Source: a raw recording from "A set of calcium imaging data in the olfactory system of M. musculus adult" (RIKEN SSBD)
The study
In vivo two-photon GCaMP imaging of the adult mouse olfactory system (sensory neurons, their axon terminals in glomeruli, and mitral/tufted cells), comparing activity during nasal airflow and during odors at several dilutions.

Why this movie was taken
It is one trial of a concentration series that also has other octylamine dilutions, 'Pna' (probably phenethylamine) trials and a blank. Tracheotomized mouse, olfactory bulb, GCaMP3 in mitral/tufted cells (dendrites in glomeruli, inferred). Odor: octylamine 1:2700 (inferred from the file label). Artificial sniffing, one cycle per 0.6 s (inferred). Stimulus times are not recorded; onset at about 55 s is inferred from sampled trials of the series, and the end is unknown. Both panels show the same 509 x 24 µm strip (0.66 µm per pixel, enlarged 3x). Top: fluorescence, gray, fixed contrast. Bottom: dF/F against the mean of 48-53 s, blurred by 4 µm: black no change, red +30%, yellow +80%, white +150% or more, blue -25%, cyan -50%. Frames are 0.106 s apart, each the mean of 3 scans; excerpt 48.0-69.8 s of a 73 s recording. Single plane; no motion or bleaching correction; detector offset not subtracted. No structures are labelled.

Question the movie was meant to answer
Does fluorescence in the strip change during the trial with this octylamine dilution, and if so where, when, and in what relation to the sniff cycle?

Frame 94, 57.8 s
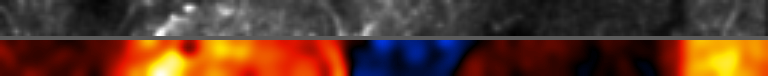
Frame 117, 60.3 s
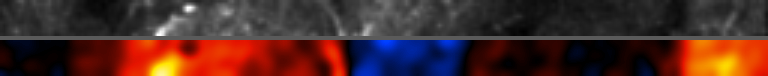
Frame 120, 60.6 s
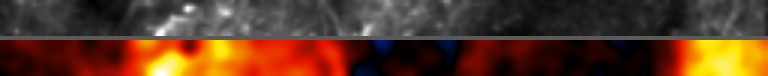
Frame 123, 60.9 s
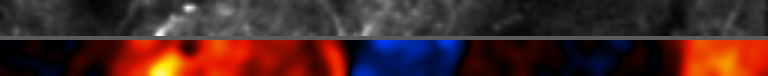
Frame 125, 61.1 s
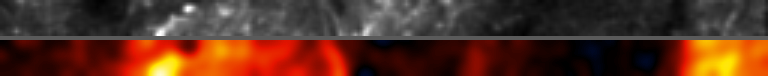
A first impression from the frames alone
A border process integrates the odor period slowly and keeps its calcium long after neighbouring dendrites have drained. Seen: the process brightens gradually, lagging the territory beside it, and is distinct by 56.0-56.7 s. It shows little sniff ripple. It holds about 30% from 61.4 to 62.9 s, while the dendrites beside it return almost to baseline, and is still faintly raised at 65-67 s. It stays in place, and the tissue changes from strongly raised to suppressed within a few micrometres on its tuft side. Known: GCaMP3 in the same strip drains much faster (the gap territory roughly halves every 0.3 s), so indicator kinetics alone do not explain the persistence. Inference: it could be a primary or lateral dendrite with slow clearance, a cell with sustained firing pooling more than one glomerulus, or a non-neuronal or periglomerular process wrapping the glomerulus. The notes report the same persistence in other odor trials, so it seems to be a property of this element.

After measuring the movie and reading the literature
A slow nerve fibre outlasts the smell
In one mouse's smell centre, a single thin fibre between two nerve-fibre clusters lights up later than its neighbours in all four odor trials examined and, in three of the four, stays lit clearly longer than almost everything else in view; the cell it belongs to is unknown.

Tests that are missing or came out against the claim come first. Neither soma nor cell type can be seen, no faster indicator or z-stack exists, and the source paper was not readable. A leaky integral trained on the other three odor trials fails to predict this movie (R2 -1.47). In octylamine 1:100 the late residue is only at the 88th percentile of the strip.

What is seen is firm. A curved fibre lies in the dark seam between an octylamine-excited territory and a tuft that follows airflow, and is nearly invisible before odor. In this trial the territory responds at 55.1 s and the fibre at about 55.9 s, the exact lag depending on how neighbouring light is removed. At 61.9-62.9 s the fibre is 88% above baseline, the territory 9%, and a residue lasts to 65-67 s. The display understated its size.

Landmarks stay within 0.25 µm and clipping is negligible. The frames average three scans, about 0.1 s, which cannot create a residue lasting seconds; the excerpt includes baseline and recovery. It is a single plane, so an unseen parent cell above or below is expected, and neighbouring light does mix into the early signal. The late ridge stands between flanks at or below baseline, so blur does not produce it.

It rises late in 4 of 4 odor trials: at the 98th-100th percentile of responding pixels in octylamine, but the 95th in Pna. Its late residue exceeds 99% of other pixels in 3 of 4. In octylamine 1:100 it peaks at 58.2 s, when its neighbours are nearly back, then mostly fades. In both Pna trials it outlasts the tuft, which has dropped below baseline. The blank has a weak trace and an odor-timed step in the glomeruli, so it is not a clean negative.

What causes it is untested. From a common start, the fall is about twice as slow in octylamine as in Pna, which leans towards continued activity over a fixed slow clearance but does not decide. One linear integral of the neighbours predicts the Pna trials well (0.82-0.85), octylamine 1:100 moderately (0.57) and this trial not at all. The post-offset rise in Pna needs subtraction; raw traces are flat.

The simplest reading is one slow-responding mitral cell's dendrite passing fast glomeruli. The nearest paper opened, PMC4219419, already reports mitral cells and glomerular interneurons with slow rise, slow decay and OFF responses. What remains new is one repeatable fibre in one animal. Tracing it to its soma would decide.

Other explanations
(1) One linear leaky integral of the neighbours (the title's reading): about 12% as a complete account. For: Oca2700 alone R2 0.97, Oca100 alone 0.95; leave-one-out prediction 0.85 and 0.82 for the two Pna trials, 0.57 for Oca100. Against: prediction of this very movie, Oca2700, fails (R2 -1.47); constants differ (delay 0.2 s, tau 2.4 s against 0.8 s, 0.8 s); pooled R2 0.73 (territory), 0.39 (tuft), 0.80 (both). Saturation could bend a true integrator, untested.
(2) Slow calcium clearance in a thin neurite as sole cause: about 12%. For: decay of 1-3 s throughout. Against: roughly twofold odor-dependent fall, delayed onset.
(3) Periglomerular or other juxtaglomerular process: about 10%. For: such cells show delayed, slow and OFF responses. Against: inferred label.
(4) Astroglial or other non-neuronal process: about 5%. For: seconds-scale delay. Against: inferred label. Not testable here.
(5) Movement, focus or clipping: about 1%. Neuropil light contributes to the early raw signal, particularly in Pna, but not the late ridge, whose flanks are at or below baseline.

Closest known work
Nearest: PMC4219419 (passages opened). GCaMP3/5 two-photon imaging; in 15 s odor many mitral cells and glomerular interneurons rise and decay slowly, only about 25% of their maxima fall within 3 s, mitral OFF responses occur, and tufted cells adapt quickly. Same: slow, late response beside faster elements. Differs: based on imaged cells, not a border fibre compared with both flanks in one strip. PMC3578271 (passages opened): juxtaglomerular ON and OFF cells within 20 µm of glomerular borders; same location. PMC6597857 (passages opened): diverse dynamics of mitral/tufted cells, with mitral responses outlasting sensory input, after single inhalations. PMC6397951 (passages opened): slow-rising and prolonged glomerular signals after odor offset. Left as new: only this one fibre's repeatable late signal next to fast neighbours. Astrocyte searches returned no glomerular astrocyte study and none was opened.

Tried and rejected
Bright-spot centroid for motion: pulled by the neighbouring dendrite, replaced by landmark correlation (first attempt failed on a code error). Simple flank subtraction over-subtracts when the tuft is bright, delaying Pna onset to 56.7-57.1 s. Fitted weights assume the fibre is silent during the earliest response; weights fitted on baseline alone give similar late values and onsets 0.2 s earlier to 0.1 s later in the odor trials. Exponential fits gave constants entangled with the free offset (for example tau 5.0 s); half-times are used. Half-times from different start times per trial overstated the differences between trials; replaced by common starts. Propagation along the fibre: no consistent order over 24 µm. Blank onset too weak to time.

